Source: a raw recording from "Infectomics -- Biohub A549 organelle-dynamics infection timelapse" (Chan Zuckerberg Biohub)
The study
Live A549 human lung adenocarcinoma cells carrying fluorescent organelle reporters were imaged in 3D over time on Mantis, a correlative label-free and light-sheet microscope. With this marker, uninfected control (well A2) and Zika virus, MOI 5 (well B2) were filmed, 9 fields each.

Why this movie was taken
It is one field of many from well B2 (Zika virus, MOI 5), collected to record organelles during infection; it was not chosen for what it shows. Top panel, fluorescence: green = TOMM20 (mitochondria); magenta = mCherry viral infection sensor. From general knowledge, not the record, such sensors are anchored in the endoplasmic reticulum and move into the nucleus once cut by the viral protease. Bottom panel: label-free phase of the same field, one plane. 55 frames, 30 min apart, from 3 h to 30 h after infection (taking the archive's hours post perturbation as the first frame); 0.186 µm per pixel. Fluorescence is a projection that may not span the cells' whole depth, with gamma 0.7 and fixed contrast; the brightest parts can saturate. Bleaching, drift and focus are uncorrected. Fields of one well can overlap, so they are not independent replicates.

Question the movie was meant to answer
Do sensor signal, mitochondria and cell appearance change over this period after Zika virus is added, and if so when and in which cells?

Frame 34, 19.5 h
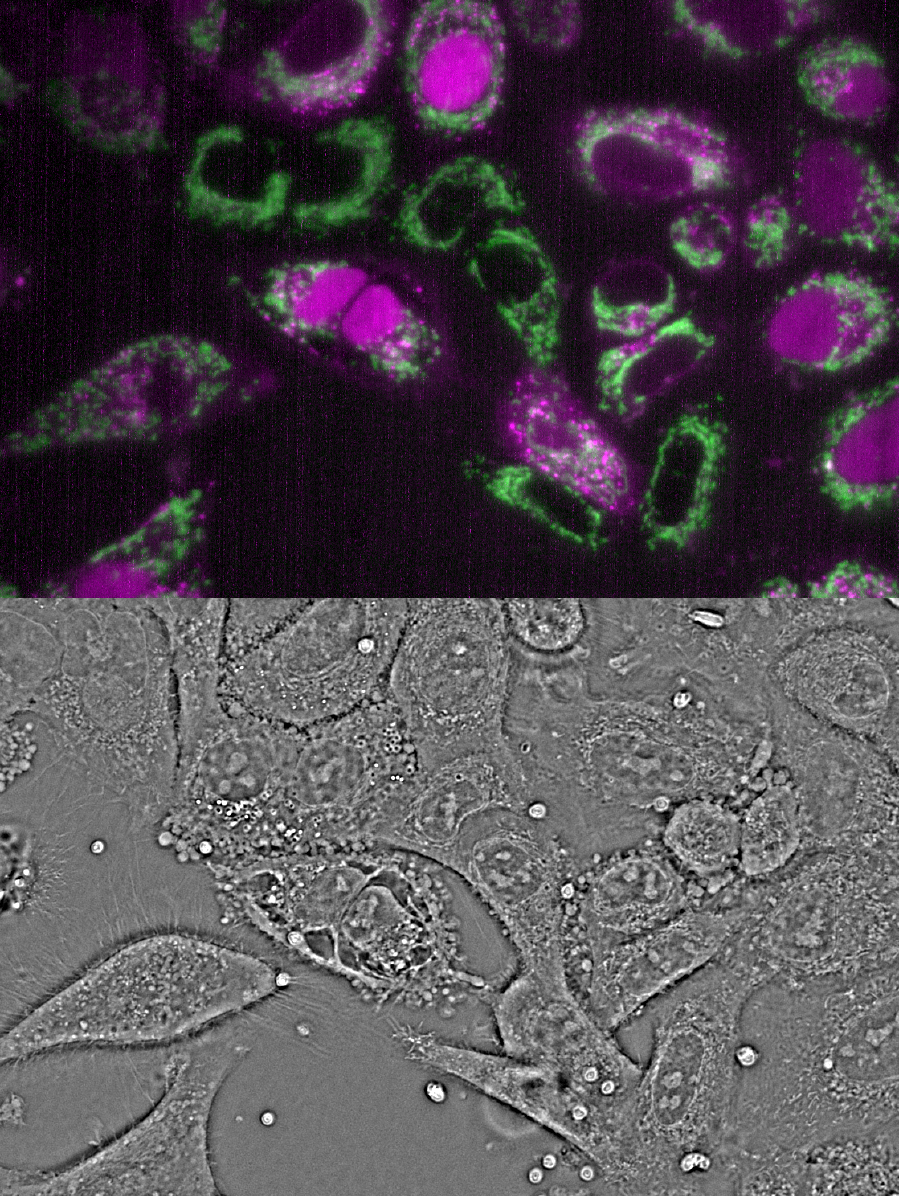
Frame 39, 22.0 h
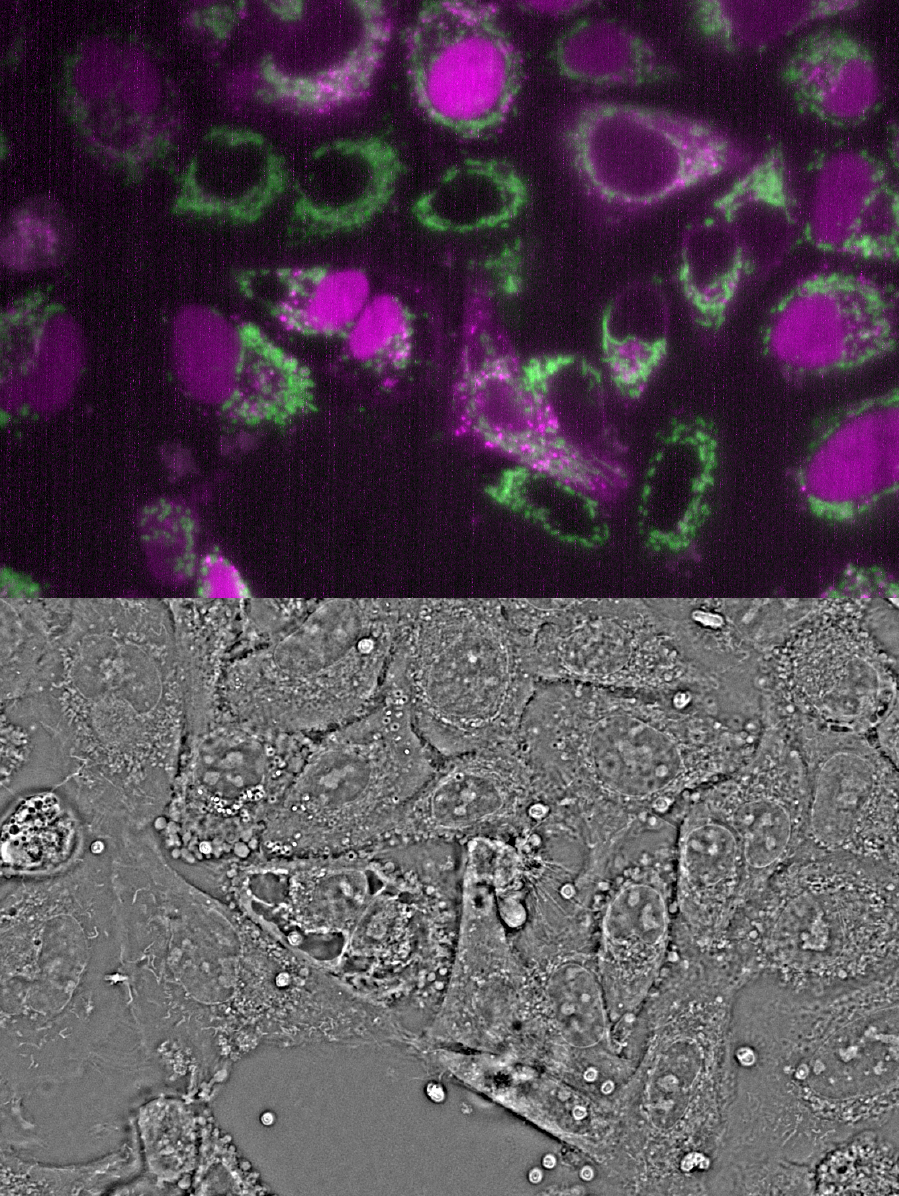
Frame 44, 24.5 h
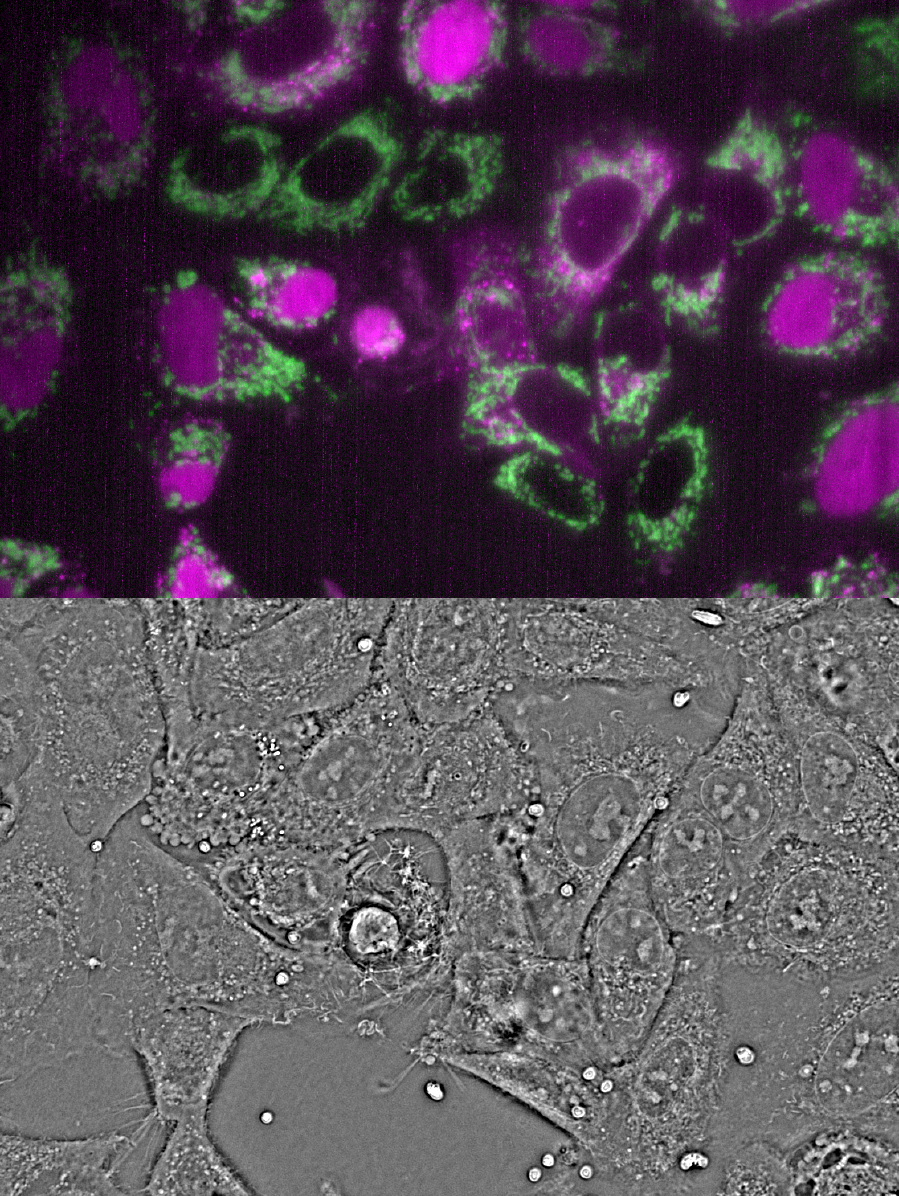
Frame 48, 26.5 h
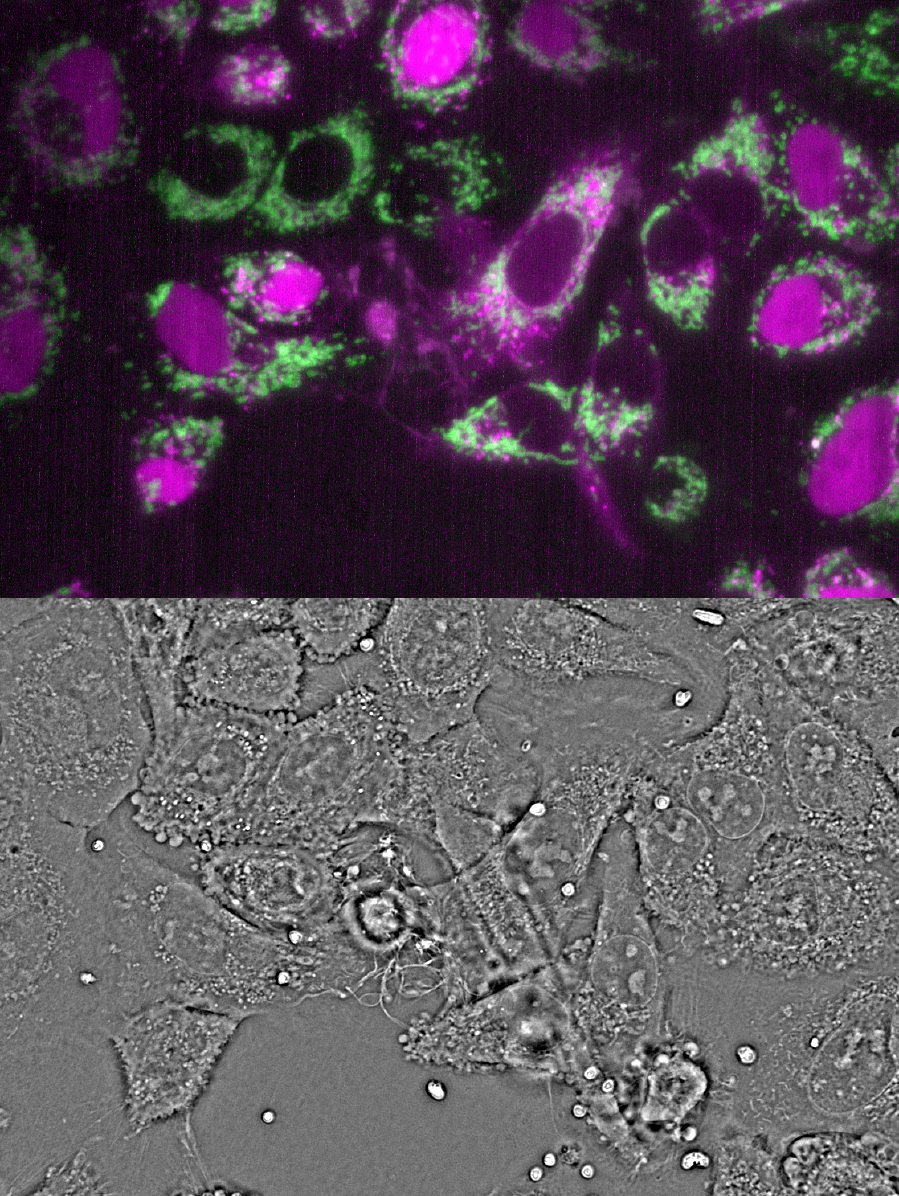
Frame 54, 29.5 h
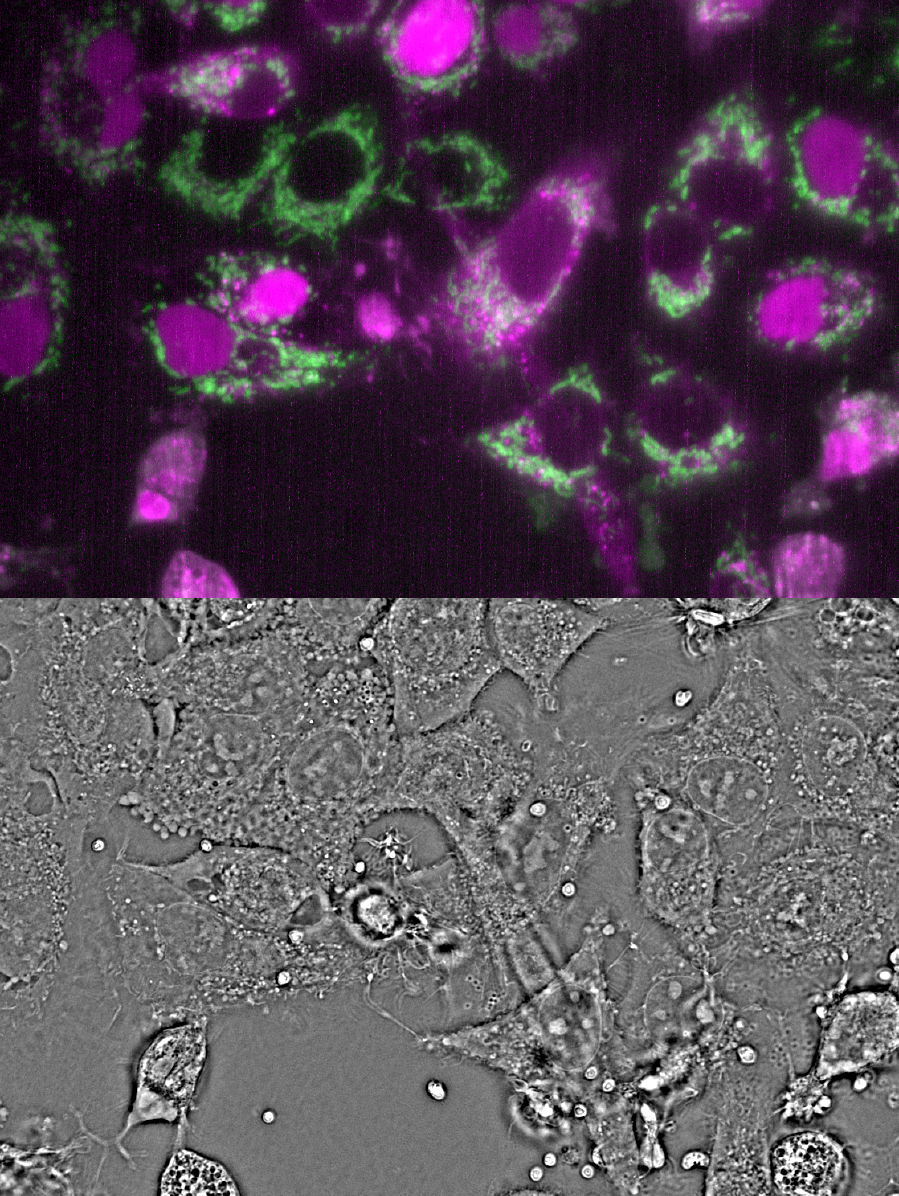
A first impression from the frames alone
Mitochondria turn granular hours before death in cells the sensor cannot report. Seen: both daughters carry continuous filamentous mitochondrial rings at 16-18 h. From about 19-20.5 h the rings become beaded, separate dots, clear at 22-24.5 h, while the cells are still attached and flat. They collapse at 25.5 and 26.5-27.5 h. The sensor-poor upper-left pair keeps networks to 30 h. The right-hand cell with a long-standing bright nucleus drifts the same way, from a dense network to scattered dots. Inference: lasting granularity without mitotic rounding may be a sensor-independent sign of infection or stress that precedes collapse by about 4-6 h, which would recover the cells lost to the sensor assay. The surviving mid-sheet sensor-poor cell is also granular late, so granularity need not mean imminent death.

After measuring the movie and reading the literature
Fragmented mitochondria preceded two of three deaths
In a Zika-exposed dish, two sister cells broke their thread-like mitochondria into dots six to seven hours before dying, but two of the four measured cells that did this were still alive when filming ended, and a third cell died without an hours-long dotted phase.

Whether these cells were infected cannot be tested, because nothing in the movie stains virus, and scoring was not blind. That limits everything below.

Mitochondria in A549 cells normally form threads. A sensor-poor cell beside a gap divides at about 15 h and its two daughters carry continuous mitochondrial rings at 16-18 h. From 19.5 h the rings break into rods and dots while both cells lie flat. Object length falls from 51 to 16 px in one (noisily) and from 131 to 20 px in the other, and the share of mitochondrial area in objects under 1.9 µm about doubles. They collapse at 25.5 and 26.5-27.5 h, 6 and 7 h after the first break. The upper-left pair keeps networks to 30 h, although its blobness at 19.5 h is no lower than theirs; only object size separates them then.

The infected fields lose focus near 22.5-24 h. The breakup starts before this and outlasts it, and artificial blur does not create dots from threads, though it exaggerates existing ones. The view is a projection that may miss part of the cell, so modest changes, including the recovery below, could reflect the depth sampled. Post-mitotic spreading may also add to the fall in object length in the right daughter.

Does fragmentation foretell death? Of seven sensor-poor cells measured, four fragmented for hours and two of these died; of the other three, one died. That is no association at this sample size. The mid-sheet sisters illustrate it. One is filamentous to 20.5 h, shows at most a slight change at 21.0 h, and is debris by 22 h. The other fragments as strongly as the doomed pair by 26.5 h, then partly lengthens its mitochondria and lives to 30 h, though small objects stay commoner than before. A cell in field 001001 is granular and attached at the end. Either survivor might have died later.

Does it mark infection? Late granular tiles are commoner in three infected fields (0.39-0.65) than in three controls (0.18-0.35), but two infected fields already differed at 3-6 h, there is one well per condition, and control cells fragment too.

So the sighting holds and the proposed early-warning use does not, on these cells. Infection, bystander stress, and imaging or culture stress remain open as causes. Zika-linked fragmentation tied to death is already in print for neural stem and glioma cells and seen in retinal cells; apoptotic fission is much faster. What is left is one sister pair with divergent fates. Blind tracking in all 18 fields with raw stacks and NS3 or E staining would settle it.

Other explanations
1. Sensor-independent sign of infection preceding death (the reader's inference). For: granular tiles commoner in infected fields; L and R died 6-7 h after onset. Against: 2 of 4 fragmented cells alive at 30 h, 1 of 3 deaths without it, control cells fragment too. No viral stain. As an infection sign about 0.3; as a dependable death predictor about 0.1.

2. Bystander stress in uninfected sensor-poor cells. For: a cell died beside L at about 15-16 h. Against: UL in the same field kept networks. Untested; about 0.3.

3. Light or culture stress common to both wells. For: late shift in 3 of 3 controls. Against: larger in the infected fields. Contributes 0.6; alone 0.2.

4. Apoptotic fission after BAX recruitment. Known kinetics are tens of minutes, not 6-7 h flat and attached. About 0.05 for L and R; it could explain the small rise in M2 at 21.0 h.

5. Focus or projection. The onset precedes the dip and dots outlast it. About 0.05 for L and R; about 0.2 for the partial recovery of M1, which could be a change in the depth sampled.

6. Post-mitotic spreading that resolves crowded mitochondria. Division about 15-15.5 h, and R mitochondrial area rises 1526 to 2502 px by 19.5 h, so part of its fall in object length may be spreading. Against: blobness, less dependent on crowding, also rises. About 0.15 as main cause.

These overlap and do not sum to 1.

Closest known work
NEAREST, PMC7785723 (passages opened): Zika fragments mitochondria in neural stem cells and SNB-19 glioma cells at 24 h, scaling with viral protein and lowering MFN2; Mdivi-1 reduces death. Same: fragmentation with Zika at a similar time, tied to death. Differs: fixed populations, other cells, infection stained. Left as new: only the order of events in a few individual live A549 cells, infection unknown.

PMC7381349 (passages opened): fragmentation and loss of potential in Zika-infected RPE cells, fixed at 48 h. Its discussion cites Yu et al. 2015 (dengue blocks fusion in A549) and Chatel-Chaix et al. 2016 (elongation in Huh-7); neither opened.

PMC6851089 (passages opened): live apoptotic fission, rapid in the 20 min after BAX recruitment completes. Differs: far faster.

PMC3447926 (abstract only): A549 mitochondria are elongated, with a DRP1 defect.

PMC9640912 (abstract only): protease-released ER reporter followed live in dengue infection; not mitochondria.

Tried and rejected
- Whole-field object length: does not cleanly separate the wells; dominated by focus and crowding. Not used.
- Blur as the cause in L and R: rejected by artificial blur of frame 30 and by onset before the dip. Blur does inflate values once dots exist.
- Blobness alone as marker of the doomed pair: fails at onset, UL 0.231 against L 0.220 and R 0.216 at 19.5 h.
- Sensor signal in L and R: faint rim copying the mitochondria, consistent with bleed-through.
- Tile statistics: not cells, not blind, overlapping the same cells over time; direction only, and two infected fields differ from controls from the start.
- Not done: raw z stack, viral stain, blind scoring, the right-hand bright-nucleus cell, per-cell traces in 002002 and control 002000.

